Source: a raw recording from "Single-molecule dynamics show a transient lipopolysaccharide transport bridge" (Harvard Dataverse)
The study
The authors follow single dye-labelled subunits of the lipopolysaccharide (LPS) transport machine (LptA, B, C, D or E) in bacteria, inferred to be live Escherichia coli. These proteins carry LPS from the inner to the outer membrane. Fast recordings are for tracking, slower ones for spot lifetimes; other sets change LptC or inhibit LpxC.

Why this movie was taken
It is one of several untreated tracking recordings of LptE, the outer-membrane lipoprotein, collected alongside sets for the other subunits. The file name adds "20uM IPTG" and "JF dye"; the IPTG's role, tag and exact dye are not stated. Yellow to white: labelled LptE by TIRF (only the cell side next to the coverslip is lit). Blue: cell bodies from one inverted phase-contrast still taken about 17 s earlier, repeated in every frame, so it cannot show change and may be offset. No stimulus. 150 frames, 0.10 s apart, 0 to 15.2 s, the start of a 51 s recording; spot-rich 30.7 µm crop, 0.080 µm per pixel. Smoothed, static background subtracted, fixed contrast, no bleach or drift correction. Spots can vanish by bleaching, blinking or leaving the lit zone; some may be dye on the glass. Brightness and spot counts are not comparable between movies.

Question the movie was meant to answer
Where do LptE spots appear, and how, if at all, do they move over time?

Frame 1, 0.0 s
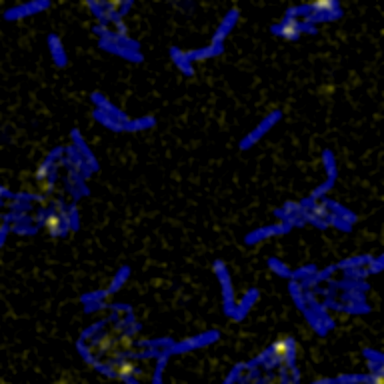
LptE works here as part of the machine that carries LPS to the surface of these rod-shaped bacteria, inferred to be *E. coli*. From earlier work, LptB2FG uses ATP to pull LPS out of the inner membrane, and LptC and LptA pass it across the periplasm. The LptD barrel, with LptE plugged inside it, then inserts LPS into the outer leaflet of the outer membrane. LptE is anchored there by its lipid tail, so its motion should report how freely the translocon moves. A tightly packed outer membrane, or a bridge to the inner-membrane complex, would be expected to restrain it, whereas LptE not yet joined to LptD might move differently.

At this moment only a handful of distinct LptE spots are lit, mostly in or beside crowded cell clusters, including a bright one at the edge of the lower cluster. Most isolated rods show none. That probably reflects sparse detectable label and the thin lit zone, not cells lacking LptE, which *E. coli* needs to survive. The brightest spots could hold several molecules, and a faint one away from any cell may be dye on glass. One frame cannot tell held from diffusing LptE; the following frames test that.

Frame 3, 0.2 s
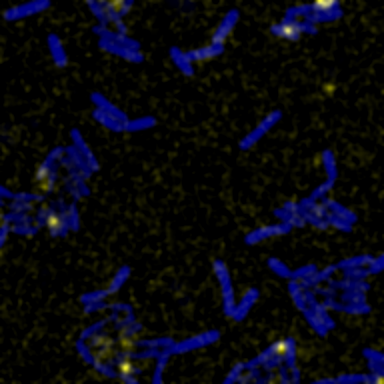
The brightest LptE spots stay put over these 0.2 s. The one at the tip of the lower cluster, and those in the left, lower-left and upper-right clusters, each remain within roughly 0.1 µm of where they began. A protein diffusing at 0.1 µm²/s, a plausible rate for a mobile membrane protein, would typically wander almost 0.3 µm in this time, so these spots are probably restrained. That fits LptE plugged into LptD in a crowded outer membrane, but at 0.01 µm²/s it would move only about 0.1 µm. Slow drift within the membrane, a bridge to the inner-membrane complex and immobile aggregates therefore all remain possible.

The spots' brightness wavers without a consistent trend, so no LptE is clearly being gained or lost. The faint spot away from any cell also persists in place, which strengthens the case for dye on the glass and warns that stillness alone does not prove a working translocon.

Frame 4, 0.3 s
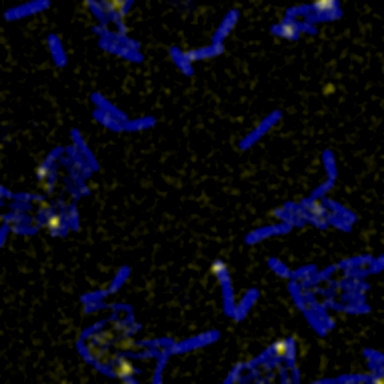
A labelled LptE at the outer pole of the longer rod in the V-shaped pair flares roughly fourfold at 0.3 s, but it does not come from nowhere. A weak glow already sat at that pole from 0.0 to 0.2 s, and the flare is centred on it. No lit spot slid there along the membrane. The likelier causes are a fluctuating dye on LptE already at the pole, a second dye switching on beside it, or a molecule moving round the curved pole into a better-lit depth. The last would need fairly quick motion: about 0.2 µm in one frame at 0.1 µm²/s, but only 0.06 µm at 0.01 µm²/s. Dye on the glass beside the pole is also possible. Synthesis and assembly of a new LptE are too slow to explain so abrupt a flare, and one spot does not show that LptE prefers poles.

The established bright LptE spots in the clusters again stay within about 0.1 µm, extending the evidence for restraint. Whether the polar spot holds its place will help separate these options.

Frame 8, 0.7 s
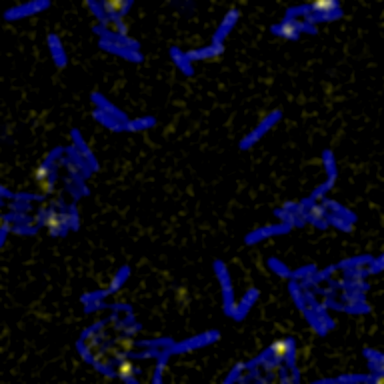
The LptE spots in the clusters remain held, while the polar one fades out in place: its flare is over by 0.4 s, a weak glow stays at the pole through 0.5 s, and by 0.6 s nothing is left. With the glow seen before the flare, signal occupied that pole for about half a second without travelling along the rod. Diffusion at 0.1 µm²/s would typically carry LptE about 0.4 µm in that time, so fast movement is not favoured, though 0.01 µm²/s would be hard to see. Bleaching or blinking probably ended it; a change in depth at the curved pole or dye on the glass remains possible.

The LptE spots at the lower cluster's tip and in the lower-left and left clusters again stay within about 0.1 µm over 0.4 s, so even 0.01 µm²/s now looks like a rough upper limit. The left-cluster spot flickers without moving, which suggests dye fluctuation rather than LptE leaving.

The off-cell spot dims at 0.4 s but stays lit in place, so dye on the glass can be as steady as the held LptE. A second dim spot has emerged on another bare patch.

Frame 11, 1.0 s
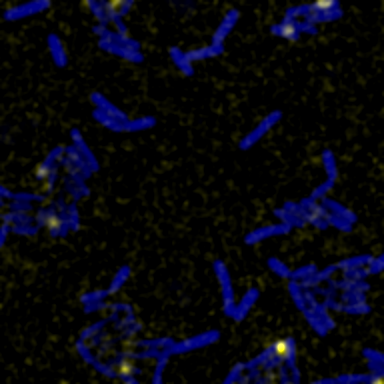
The LptE spots in the clusters stay held through the first full second, while a fainter, spread-out signal is lost around them. The held spots at the lower cluster's tip and in the lower-left, left and upper-right clusters all remain within about 0.1 µm. Free diffusion at 0.01 µm²/s would typically carry them about 0.2 µm in that time, so long-range mobility is probably only a few thousandths of a µm²/s or less. Rapid jiggling inside a tiny confined patch would look the same, as would an immobile aggregate.

The diffuse signal filling the lower-left cluster falls by more than half over this second. The bare glass barely changes, so early bleaching of many weakly lit molecules is likely. They could be LptE too mobile or too far from the glass to form spots, free dye, or cell autofluorescence.

The tip spot brightens abruptly at about 0.9 s while the lower-left one dims. Opposite changes in place argue against a field-wide change in illumination, and no spot approaches the tip as if a second LptE were joining it. Dye fluctuation, or slight movement in depth, is likelier than assembly or loss of a translocon.

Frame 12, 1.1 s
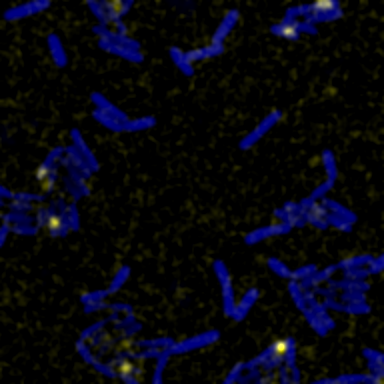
The clustered LptE molecules remain held, and the main change is in how brightly they report. The left-cluster LptE brightens over 0.1 s while shifting no more than about 0.1 µm, close to what localisation noise and slow diffusion could give. It has flickered by similar amounts before, so dye fluctuation or a small change in depth is likelier than a second LptE arriving; none is seen approaching. The lower-cluster tip and lower-left spots stay in place, so the case for restraint stands but gains little from one more frame.

A spot at the lower-right margin, bright at 1.0 s, is about half as bright at 1.1 s but still lit. Blinking or a small movement in depth could explain this. Because it is cut by the crop's corner, movement partly out of view is possible too. The dip therefore does not show that LptE left a translocon.

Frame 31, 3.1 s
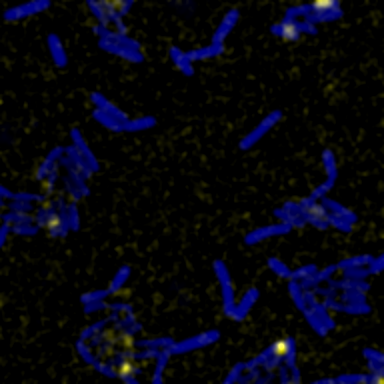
The persistent LptE spots behave as if tethered. Those at the lower cluster's tip and in the lower-left, left and upper-right clusters stay within about 0.1 µm over another 2 s, whereas free diffusion at even 0.003 µm²/s would typically carry them about 0.15 µm. Long-range mobility is therefore probably near 0.001 µm²/s or less. In other work, LPS and an outer-membrane receptor roam within domains about 0.5 µm across [PMC13043748], so this stillness is tighter than ordinary outer-membrane crowding. LptE held in LptD with a further tether, such as a bridge to the inner-membrane complex, would fit. An aggregate or dye stuck to the glass would look as still.

A labelled LptE at the outer edge of the cluster just above the left one holds its place, then loses most of its signal within about 0.1 s near 2.7 s. So abrupt a loss without travel makes bleaching or blinking likelier than escape.

Signal at the lower-right margin is strong again by 2.0 s, so its earlier dip was reversible. The lower-left cluster also shows more diffuse signal at 3.1 s, possibly mobile or out-of-focus LptE, but it is too faint to track.

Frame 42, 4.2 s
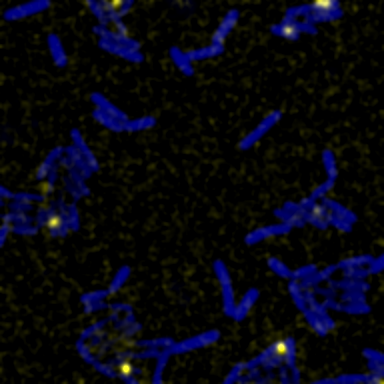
The held LptE molecules remain in place past 4 s, so they behave as long-lived residents rather than molecules pausing briefly. Those at the lower cluster's tip and in the lower-left, left and upper-right clusters stay within about 0.1 µm of their 3.1 s positions. This supports the earlier mobility limit near 0.001 µm²/s, without separating LptD-bound LptE from an aggregate.

The lower-left cluster's diffuse signal shifts among weak patches but keeps about the same total through 4.2 s, while the held LptE below it brightens. Nothing is therefore drained from the diffuse signal to feed the held site. The patches lie roughly 2 µm away and nothing is seen crossing between them, so dye fluctuation in the held spot is likelier than capture of mobile LptE. One patch strengthens at about 4.1 s; a dye switching on there is possible.

The spot on bare glass below the upper-right cluster flickers, briefly brighter at 3.8 s and weak at 4.2 s, at its original site. That fits dye stuck to the glass. The lower-right margin signal drops out for a single frame at about 3.5 s and returns at once, as a blinking dye would.

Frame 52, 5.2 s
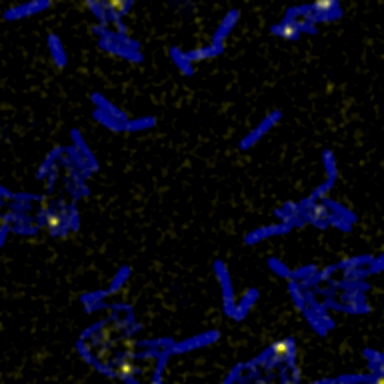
The held LptE molecules stay anchored past 5 s while their signal flickers, so these dips probably report the dye rather than LptE leaving and rebinding. The left-cluster LptE falls to a weaker, slightly smeared spot at 4.7 s and is bright again by 4.9 s. The lower-left one dims from 4.4 s and recovers by about 5.0 s. Each returns to within roughly 0.1 µm of its earlier position, whereas a replacement molecule would have to land on the same site. The tip LptE stays bright throughout, which argues against a field-wide lamp or focus change, though small local movements in depth remain possible.

In the lower-left cluster, one of the faint patches proves to be a short-lived site: it sharpens into a compact LptE spot at 4.8 s, without a traceable approach, and weakens again by 5.2 s while the held LptE recovers. A blinking dye on LptE held there for about a second is likely; the rest of the diffuse signal is too weak to follow.

At the upper edge of the upper-right cluster, one of two closely spaced LptE sites dims between about 4.6 and 5.2 s while its neighbour stays lit, so bleaching or a local depth change is likelier than loss of a whole cluster. The lower-right margin signal stays intermittent.

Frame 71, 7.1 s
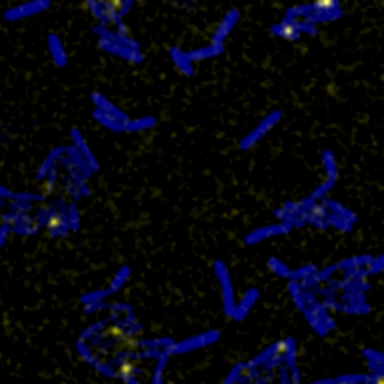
The LptE site at the tip of the lower cluster loses about two thirds of its signal between 5.2 and 5.4 s, without travelling. A weak remnant then holds steady apart from flicker through 7.1 s, within roughly 0.1 µm of the old position. The lower-left LptE stays bright during the drop, so field-wide dimming is unlikely. If this site holds several labelled LptE molecules, some may have bleached while others stayed lit, but unstable emission or a small local depth change could also explain it. LptE leaving its site is less likely, because the residual signal stays put.

At the upper edge of the upper-right cluster, an LptE site goes dark at 5.7–6.0 s, relights for a frame, goes dark again at 6.2–6.3 s and then shines steadily from the same place, while a neighbour about 0.5 µm away stays lit. Such on–off switching at a fixed site shows that signal can vanish and return with no LptE seen moving.

In the lower-left cluster, a compact LptE spot appears at about 7.0 s. A weak, fixed patch about 1.4 µm away persists, so it did not move there; dye switching on or entry into the lit zone is likelier. The bare-glass spot below the upper-right cluster remains lit in place throughout.

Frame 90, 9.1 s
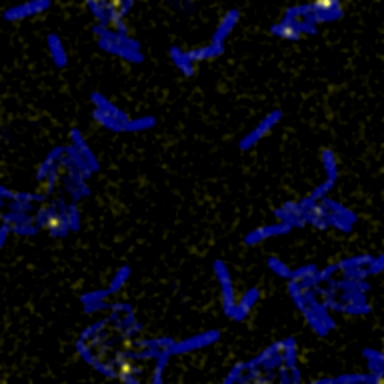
The held LptE molecules keep their places, while a neighbour in the lower-left cluster proves short-lived. The compact LptE spot there at 7.1 s is gone in the next frame, so it lasted only about 0.2 s. A weak patch about 1.4 µm away stays lit in the same place, as it has from the start. Movement between them is unlikely: the patch does not brighten as the first spot vanishes, and no intermediate position is seen. Bleaching, blinking or exit from the lit zone explains the loss more simply.

The long-lived lower-left LptE dims at 7.4–7.8 s, flares at 8.2 s and ends bright within about 0.1 µm of where it was. The left-cluster LptE also stays fixed and lit, so fluctuating dye, rather than repeated unbinding and recapture, remains likeliest. The lower-cluster tip stays at its reduced level, flickering around it without travelling. A stable, fixed remnant fits LptE still resident at that site, but it does not count molecules or show a translocon coming apart.

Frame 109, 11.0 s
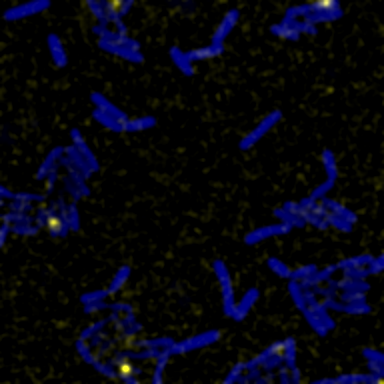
An LptE site at the near end of the upper-right cluster loses about three quarters of its signal in a single frame: it is bright and fixed through 9.7 s, drops by 9.8 s, and only a weak glow is left at the same place at 11.0 s. No spot moves off along the cells. So abrupt a loss fits bleaching or a long dark state of the dye better than slow dispersal of an LptE aggregate; fast release or exit from the lit zone is not excluded. The bare-glass spot nearly 6 µm away was already lit before the drop and stays lit after it, so it is not the lost LptE.

The brighter site at this cluster's upper edge, like the left and lower-left LptE, stays put. The last two flicker largely independently of each other, which points to their dyes or local depth rather than a shared change in illumination. The tip site keeps its weak, fixed remnant.

Near one pole of an isolated rod, a labelled LptE flashes for a single frame at 10.9 s and leaves nothing distinct behind. Blinking, or a mobile molecule crossing the lit zone within about 0.1 s, could do this; its path cannot be read from one frame.

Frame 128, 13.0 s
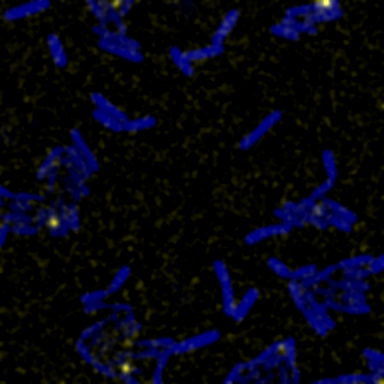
The held LptE molecules remain in place while their signals fluctuate, giving no sign that any is released. The lower-left and left LptE stay within about 0.1 µm of their earlier positions, as does the site at the upper-right cluster's upper edge. At 0.001 µm²/s, diffusion would carry LptE only about 0.09 µm in 2 s, so this interval supports the mobility limit without tightening it. The lower-left LptE is bright at 11.6 s while the left one is dim, yet at 12.6 s the left is the brighter of the two, as expected if each dye fluctuates on its own.

The bare-glass spot below the upper-right cluster, lit since the start, vanishes at about 12.1 s and does not return by 13.0 s. Abrupt loss at a fixed site is how stuck dye should bleach, and it resembles the losses at LptE sites, so neither stillness nor sudden darkening identifies a working translocon.

In the right-hand cluster, the weak LptE site present since the start stays lit at the same place, consistent with held LptE but too faint to exclude separate molecules. The near-end site of the upper-right cluster stays at its weak residual level, favouring bleaching or a long dark state over brief blinking.

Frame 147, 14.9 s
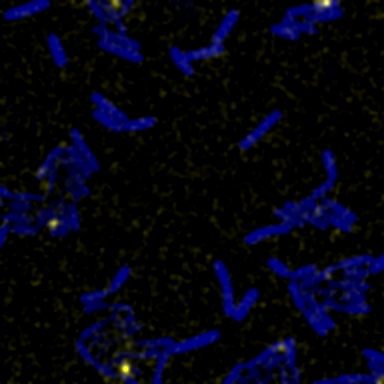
The held LptE molecules finish this stretch still anchored, so restraint lasting many seconds is the most consistent behaviour in the movie. The left and lower-left LptE stay within about 0.1 µm, and their averaged positions have drifted no more than about 0.05 µm in nearly 15 s. Free diffusion at even 0.0001 µm²/s would typically give about 0.08 µm, so long-range mobility is probably below that. In other work, confined LPS and an outer-membrane receptor move at about 0.02 µm²/s within roughly 0.5 µm domains [PMC13043748]. Crowding alone therefore explains this stillness poorly; a tether such as the bridge to the inner-membrane complex would explain it, but so would an aggregate or stuck dye.

The lower-left LptE dims at 14.3 s and is bright again in place by 14.6 s, while the left one, bright around 13.6 s, ends weaker. This again favours dye fluctuation or local depth changes over release. The tip site keeps its weak, fixed remnant, so some label remains there. In the large cluster at lower right, a faint spot emerges at 14.6 s and persists at 14.9 s with no visible approach; dye switching on or entry into the lit zone is likelier than new assembly.

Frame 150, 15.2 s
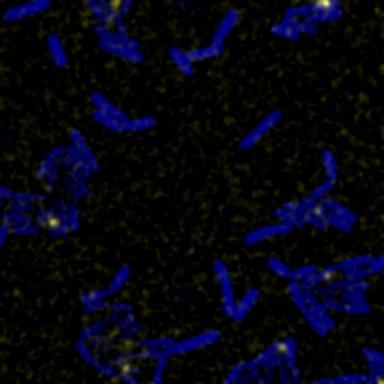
The held LptE molecules stay in place to the last frame, and what changes is emission. The lower-left LptE loses much of its signal between 14.9 and 15.0 s and stays weak through 15.2 s, without shifting detectably. As it dims, a faint LptE site in the same cluster, lit since the start, flares for one frame roughly 2 µm away. A transfer is very unlikely: covering 2 µm in 0.1 s would need about 10 µm²/s, far faster than long-range movement plausible for an outer-membrane protein, and the original site still glows. A dye briefly brightening at the second site is likelier. The left and upper-right LptE remain lit, arguing against field-wide dimming.

The tip site stays at its reduced level, and the faint spots in the two right-hand clusters persist in place. Overall, the trackable LptE looks strongly restrained over 15 s, consistent with LptE lodged in a tethered LptD, but the movie cannot identify what holds it or exclude aggregates or stuck dye.

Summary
LptE plugs the LptD barrel in the outer membrane, where, from earlier work, LPS arriving from the LptB2FG–LptC–LptA bridge is inserted into the cell surface. A translocon in that crowded membrane should move little, and the trackable LptE here behaves that way. From 0 to 15.2 s, spots in the left and lower-left clusters and at the lower cluster's tip stay within about 0.1 µm, and their averaged positions drift no more than about 0.05 µm. Long-range mobility is therefore probably below 0.0001 µm²/s. That is stiller than the roughly 0.5 µm domains in which LPS and an outer-membrane receptor roam in other work [PMC13043748].

What changes is mainly emission, often abruptly. The tip site is bright until 5.2 s, drops by 5.4 s, and stays weak in place to the end. The upper-right cluster's near-end site drops in one frame at 9.8 s, leaving a weak glow. One of two neighbouring sites at that cluster's upper edge dims around 5 s; the other switches off and on at 5.7–6.3 s. Brief signals include a polar flare at 0.3 s, a lower-left spot at 7.0–7.1 s and a one-frame flash on an isolated rod at 10.9 s. Bleaching, blinking or leaving the lit zone explains these better than translocon assembly or loss.

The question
Partly answered. Distinct LptE spots appear mostly in or beside cell clusters, and few isolated rods show any. This cannot establish a preferred site, because label is sparse, only the coverslip side is lit, and the phase image is earlier and possibly offset. Motion is clearer: the lasting spots stay put, as comparing 0.0, 4.2, 11.0 and 15.2 s shows for the left and lower-left clusters. The stillness is not a limit of the method, because LptC spots in another recording of this set move at about 0.03 µm²/s by the same measure. No LptE spot here follows a traceable path. Fast LptE would blur or leave between frames, so a mobile pool could be missed. A bare-glass spot stays lit in one place until about 12.1 s, then vanishes abruptly. It wanders no more than equally faint spots in the clusters, so stillness alone does not prove membrane-bound LptE.

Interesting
1. The tip site falls quickly between 5.2 and 5.4 s but keeps a fixed remnant to 15.2 s. The loss is several times the whole signal of the bare-glass spot, so several labelled LptE molecules may share the site, as a translocon cluster or an aggregate. Confidence is low, since dyes differ in brightness, the site saturates and local depth could change. Step counting on raw intensities, calibrated with single dyes, would test it.

2. The lower-left cluster shows diffuse signal that loses more than half its strength in the first second and then lingers, and a bent chain of rods at the top glows weakly along its length. Either might include mobile LptE not yet joined to LptD. Confidence is low; free, out-of-focus or blinking dye or autofluorescence fits too. Shorter exposures, LptD depletion and an unlabelled-cell control would help.

3. Lasting spots sit mostly in clusters. Cell contact might favour retention, but clusters also hold more cells and could trap dye. Confidence is very low. Spots per membrane area, from simultaneous cell outlines and a tag-free strain given the dye, would test it.

